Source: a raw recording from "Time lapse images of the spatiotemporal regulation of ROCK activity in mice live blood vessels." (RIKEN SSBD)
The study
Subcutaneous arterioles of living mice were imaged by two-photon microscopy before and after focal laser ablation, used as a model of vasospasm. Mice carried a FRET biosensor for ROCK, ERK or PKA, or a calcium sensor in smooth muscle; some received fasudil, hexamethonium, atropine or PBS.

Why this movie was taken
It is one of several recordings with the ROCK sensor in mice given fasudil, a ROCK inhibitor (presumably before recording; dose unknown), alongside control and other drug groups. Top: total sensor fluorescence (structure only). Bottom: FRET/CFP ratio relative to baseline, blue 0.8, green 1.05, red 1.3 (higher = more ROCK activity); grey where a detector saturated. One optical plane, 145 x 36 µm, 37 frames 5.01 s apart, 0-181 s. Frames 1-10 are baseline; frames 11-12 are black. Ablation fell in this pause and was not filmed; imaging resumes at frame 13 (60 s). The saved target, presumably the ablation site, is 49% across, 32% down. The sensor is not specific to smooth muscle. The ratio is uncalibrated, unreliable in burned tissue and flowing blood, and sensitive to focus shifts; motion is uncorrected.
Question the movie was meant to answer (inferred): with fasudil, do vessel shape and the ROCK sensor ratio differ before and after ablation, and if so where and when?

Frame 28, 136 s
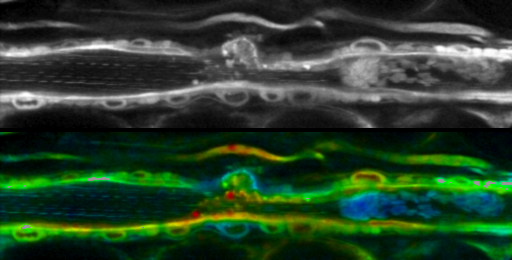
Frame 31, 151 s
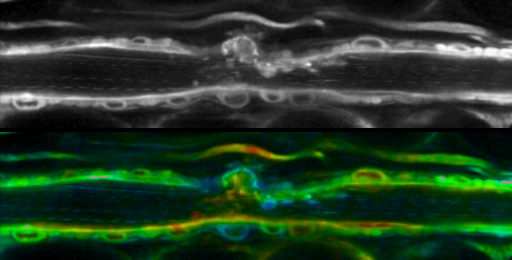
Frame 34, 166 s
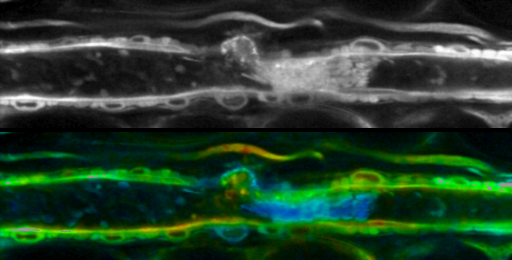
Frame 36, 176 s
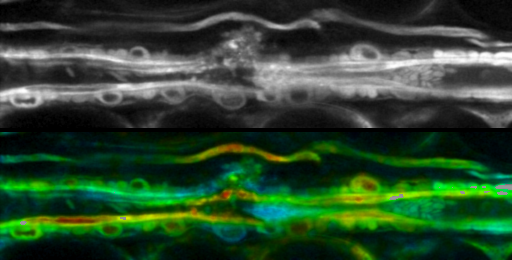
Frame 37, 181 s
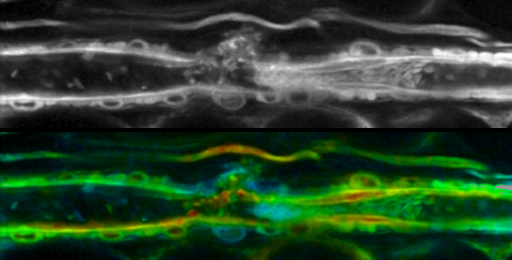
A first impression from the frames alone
The plug's own sensor ratio climbs from near the bottom of the scale to mid-range within about 15-20 s of packing. Seen: the lumen material reads very low at 136 s and again at 156-166 s. It becomes intermediate at 171 s, and by 176-181 s much of it, including the packed bodies at its far front, reads near mid-scale. Scattered free blood cells on the wider side still mostly look low. The notes set the plug's ratio aside as unreliable, but by 171 s the material is packed and slow, so motion is a weaker objection. Established: platelet activation engages RhoA/ROCK, which drives shape change and clot contraction. Inference: blood cells in the plug may switch on ROCK-like kinase activity as they pack, despite fasudil, while the plug changes from granular to streaky. Alternatives are light from the closing wall mixing into the plug, optical overlap, or dim-signal ratio bias.

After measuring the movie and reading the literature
Fresh blood plug's kinase-sensor ratio rises within seconds
After a laser injury in one mouse arteriole, the blood-cell plug that filled the vessel started with a low ROCK-sensor reading that rose within 15-20 seconds; a small early part of the rise looks local to the plug and recurs, more weakly, in one other vessel, but the larger part coincides with the vessel clamping down and may be optical, and the cause is untested.

What cannot be tested comes first: there is no dead sensor, platelet label, raw channel data or volume stack, so the cause of this change is unproven.

The change itself is seen. Fresh packed bodies at the plug front read about 0.88 at 136-166 s, 0.94 at 171 s, 1.00 at 176 s and 1.03 at 181 s; the root, anchored at the injury, moved only from 0.88 to 0.94. It is not faint-signal bias, since it persists at matched brightness, nor whole-field drift, since the adventitial band stayed flat. Subtracting each body's surroundings leaves a rise from 0.83 to 1.03.

The interpretation needs splitting. Between 166 and 171 s, before the strong pinch, a fixed front box rose from 0.88 to 0.94 at unchanged brightness. Wall light would need to supply a third of its signal, but fine contrast fell only 5%, and upstream free cells showed no change, though only six were measured. A second fasudil vessel, 10d, stayed wide while its plug dipped, then rose by 0.045 (CI 0.014-0.066); upstream cells did not. This is what a sensor change within aggregating blood cells, probably platelets, would look like. Walls were already encroaching at 171 s in the main movie, however.

The larger late step, seen in one plug, coincides with narrowing and an apparent plane shift. By 176 s the wall occupies the former front box, and upstream free cells, outside the plug, jumped by 0.095. Long before this plug, in the constricted vessel, free cells read about 1.0 and dropped by 0.095 on reflow; 10d did the same. Blood cells therefore read higher in constricted vessels whether packed or not. Wall light or altered haemoglobin absorption could do this, as could a shared biological response. I think optics and geometry dominate here.

Counting all plug-like material, one of four rose strongly, one weakly, one was flat and one inconclusive; an earlier aggregate in the main movie barely rose while dispersing. Two other movies showed no plug. This is therefore not a general property of plugs on present evidence.

Even the early step need not be ROCK: fasudil was given, and other kinases or pH could move the sensor. The nearest paper I opened, a review, reports ERK and PKA sensors rising in platelet aggregates in mice. A ROCK-sensor rise would be a new case of that known kind. I found no print report, but the source paper was not reachable.

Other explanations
1. Wall light mixing into the plug: likely main contributor at f36-37 (fixed front box reads as wall). For the early step, contrast loss is too small, and 10d rises without closure. But free cells in constricted vessels also read high after the same subtraction, so that correction is imperfect. About 45% for most of the total rise.
2. Less haemoglobin above the plug as red cells are displaced, so less selective loss of yellow-green light (inference from known spectra; untested). For: ratio follows lumen width, and this would leave contrast intact. It also fits a plug filling the lumen in 10d. About 15% as main cause.
3. Real ROCK-driven sensor change in activated platelets: fits timing, but fasudil was given and there is no dead-sensor control. About 20% for a measurable share.
4. Real sensor change not due to ROCK (PKA or another kinase, pH, ATP): about 20% for a measurable share. ERK and PKA are reported to rise in platelet aggregates.
5. Turnover or sorting of cells at the moving front (about 60 px shift at f35-36): about 10%. The fixed root also rises.
6. CFP bleaching of stationary cells: about 5%; stationary adventitia is flat.
7. Dim-signal or offset bias: under 5%; matched-intensity comparisons disfavour it.

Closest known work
Nearest: PMC7383902 (opened), a review describing Hiratsuka et al., who used ERK and PKA FRET-sensor mice and found ERK rapidly activated at the core of contracting platelet aggregates, with PKA almost simultaneous. Same: kinase FRET sensor, living mouse, rise inside packing platelets. Differs: ERK/PKA, not ROCK; the primary paper was not reachable. Left as possibly new: a ROCK-sensor rise, its 5-20 s timing under fasudil, and its unevenness along the plug.
PMC6191445 (opened): platelet cGMP FRET in mouse cremaster arteriole thrombi, highest at the shear-exposed periphery and tied to growth. Same: changing FRET in an in vivo thrombus. Differs: cGMP sensor, a brake on thrombosis, platelet-specific expression.
PMC13578819 (opened): ROCK FRET sensor in mouse vas deferens smooth muscle, rising within 10 s of stimulation. Same: in vivo ROCK-sensor kinetics. Differs: no blood or thrombus.
PMC8394358 (opened): clot-retraction review; the ROCK search returned no relevant passage.
PMC10877441 (abstract only): myosin inhibition and clot contraction; no ROCK sensor.

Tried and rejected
Rejected as sole causes: dim-signal bias (matched intensity), whole-field drift (flat adventitia), and additive wall haze for the early step (contrast test). Stasis alone was disfavoured: upstream cells in 10d were slow for about 15 s in a wide lumen and did not rise.
Withdrawn: using the mid-box rise in F and fall in C over f34-36 as evidence of FRET, because the wall had entered that box.
Failed measure: half-maximum width where the plug fills the lumen (columns 330-360), so only left and far-right widths are used. The first free-cell pass without background subtraction was replaced by a check.
Could the processing have made it? The panels are smoothed, clipped and colour-coded, and these are single-plane frames 5 s apart. Smoothing can carry wall colour a few pixels into the plug, and one plane cannot exclude roof or floor wall. This can explain f36-37, less easily 10d. No averaging over frames was used. The last literature search was refused (limit).

